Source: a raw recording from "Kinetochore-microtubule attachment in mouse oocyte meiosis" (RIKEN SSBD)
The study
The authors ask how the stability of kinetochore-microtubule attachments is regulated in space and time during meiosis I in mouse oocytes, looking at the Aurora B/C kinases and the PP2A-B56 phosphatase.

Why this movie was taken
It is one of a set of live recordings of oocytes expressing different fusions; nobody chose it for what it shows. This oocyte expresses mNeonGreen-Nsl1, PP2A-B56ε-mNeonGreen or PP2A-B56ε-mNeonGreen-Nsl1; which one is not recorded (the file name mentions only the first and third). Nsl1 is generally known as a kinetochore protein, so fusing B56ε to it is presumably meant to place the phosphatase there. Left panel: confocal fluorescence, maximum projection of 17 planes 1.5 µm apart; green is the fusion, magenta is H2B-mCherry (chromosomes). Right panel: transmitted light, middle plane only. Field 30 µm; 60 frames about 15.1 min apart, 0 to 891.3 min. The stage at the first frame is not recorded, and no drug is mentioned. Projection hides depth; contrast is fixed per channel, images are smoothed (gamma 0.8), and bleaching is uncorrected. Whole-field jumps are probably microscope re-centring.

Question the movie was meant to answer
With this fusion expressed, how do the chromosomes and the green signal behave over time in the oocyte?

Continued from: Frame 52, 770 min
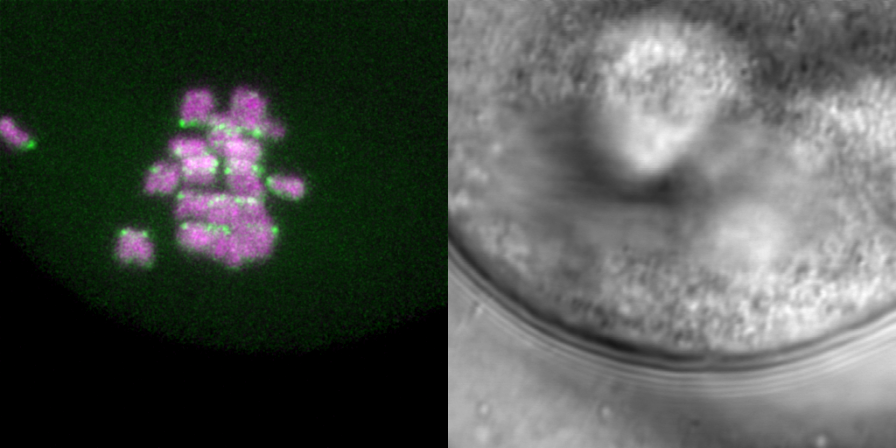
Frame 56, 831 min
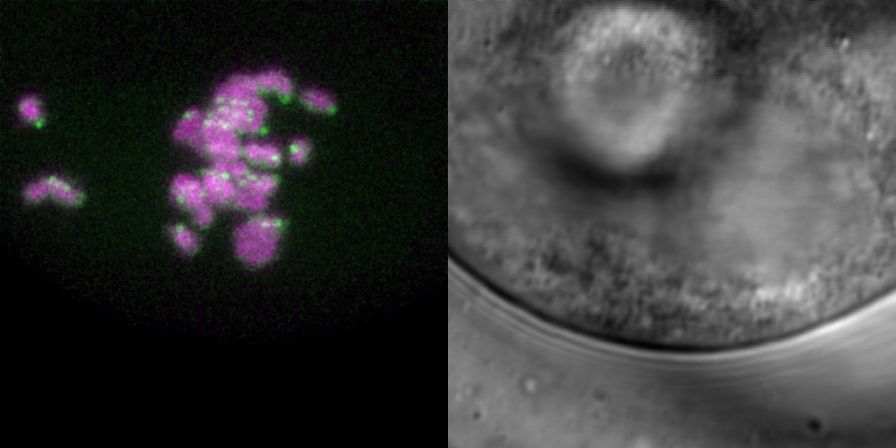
The oocyte's near-metaphase II arrangement does not hold. At 786 min the chromosomes form their most regular band, about 7 µm thick and 12 µm long, but it skews by 801 min and has opened into gapped clusters by 831 min. Tilting could blur a plate, but individual chromosomes also move independently, so attachments are probably failing to hold them at the equator.

One V-shaped chromosome, its arms splaying from an apex with puncta as in a telocentric dyad, recedes to about 6 µm from the band. Another first moves outward, then partly returns, puncta facing the band. Small bodies with apparently single puncta separate at the lower edge by 816 min and the upper edge by 831 min, the latter's punctum leading outward. Poleward pulling on unbalanced chromosomes, or early loss of sister cohesion, could explain these.

Granule-poor, faintly streaked cytoplasm is now clearer on the band's other side, supporting a bipolar spindle. Without two separating groups, anaphase II has not begun.

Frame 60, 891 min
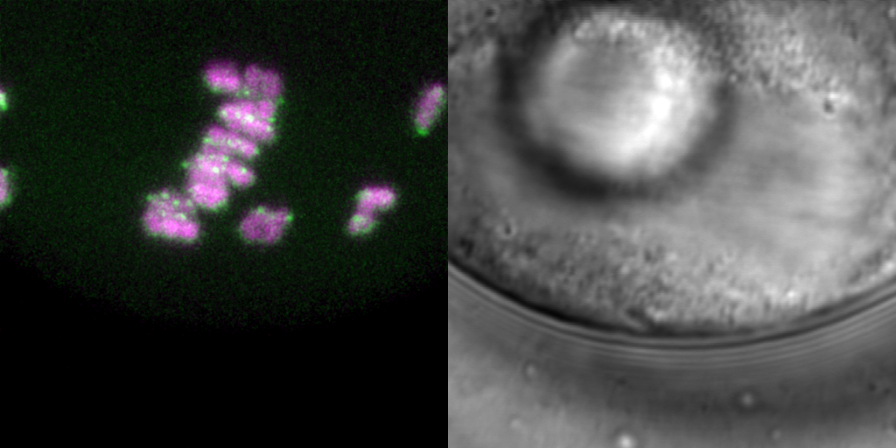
The oocyte ends the movie still in meiosis II, with a tighter plate but more chromosomes stranded, so the loosening at 831 min was temporary. By 861 min the central chromosomes stack into a column, and by 891 min most of it is about 4-5 µm thick, with a cluster slipping out of line at its lower end. Fusion puncta lie along both flanks, as sister kinetochores facing opposite poles would. Streaks crossing the granule-poor cytoplasm beside it support a bipolar spindle.

Meanwhile bodies leave the column in both directions. One moves from about 5 to 12 µm away, mainly between 846 and 876 min; another follows to about 10 µm, while others sit at the opposite field edge. They are probably near the poles. Unbalanced attachments or early cohesion loss could cause this; puncta cannot separate dyads from chromatids reliably. The column stays unsplit, so this is not coordinated anaphase II. Early anaphase I and poor alignment fit disturbed attachment control, but the construct remains unproven.

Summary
Meiosis I should separate homologues after kinetochores attach to opposite spindle poles, with Aurora B/C destabilising attachments and PP2A-B56 stabilising them. This oocyte began in prophase I, broke down its nuclear envelope within 15 min, and resolved its bivalents mostly by 60-76 min. They spread as a ring, fusion puncta mostly facing an inner space where microtubules probably assembled. Some bivalents stretched from 136 min, and from 227 to 287 min the set compacted into a loose, skewed band nearer the cortex. Anaphase I followed by 302 min without a tight plate. Cytokinesis produced a broad polar body, about 30-35 µm wide, similar to those of other oocytes in this set.

Without visible decondensation, chromosomes in both cells spread again from 408-453 min, resembling prometaphase II. The oocyte's chromosomes gathered into a band by 680-695 min, loosened by 831 min, then formed a tighter but incomplete plate by 891 min, with several stranded outside and no coordinated anaphase II. A refractile droplet, present since prophase and probably injection oil, lies close to these late chromosomes.

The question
Partly answered. The fusion marks clustered spots in chromatin at 0 min, then resolves to kinetochore-like puncta (45-196 min). They dim around anaphase but persist, and sharpen again in meiosis II. Fusion also appears between the separating chromosome groups (302-347 min) and at the cell boundary until 468 min. In meiosis II it additionally coats the chromosomes, increasing several-fold between 453 and 786 min and then holding. Chromosomes enter anaphase I poorly aligned, 4.5-5 hours after envelope breakdown, and align poorly in meiosis II (514-891 min). Three other oocytes of the set took about 6-7.5 hours and formed plates of stretched bivalents first.

This fits prematurely stabilised attachments or a weakened checkpoint, but microtubules are unlabelled, and this oocyte's construct and those of the other three are unrecorded, so none is a known control. Midzone signal makes a B56ε fusion likelier, not proven. The movie therefore describes the behaviour but cannot assign it to kinetochore-targeted phosphatase.

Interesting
1. The fusion spreads from kinetochores over whole chromosomes during meiosis II, far more than H2B-mCherry brightens. In two other oocytes, signal on the chromosomes stays weak or fades. B56 binds KIF4A (PMC12357305), which in other cells occupies chromosome axes as well as the anaphase central spindle (PMC7041678), so one partner could explain both sites. The increase is fairly sure, the partner a guess. Test: deplete KIF4A, or mutate the B56 groove that binds such partners, and follow both signals.

2. Fusion strands between the chromosome groups gather into one midbody-like mass. The three other oocytes show no comparable strands, only small or faint bodies later. B56 may act in central spindle organisation or cytokinesis. The structure is moderately sure, its function unknown. Test: co-image tubulin and a midbody marker such as MKLP1, and compare Nsl1 alone, B56ε alone and a fusion unable to bind PP2A.

3. Chromosomes leave the meiosis II plate in both directions as its core tightens (846-891 min). Unbalanced attachments, early cohesion loss or obstruction by the droplet could explain this. Departure is clear, cause uncertain; another oocyte with a droplet beside its spindle kept a compact plate. Test: count kinetochores in three-dimensional stacks, stain cold-stable microtubules and shugoshin-2, and compare oocytes without a droplet.

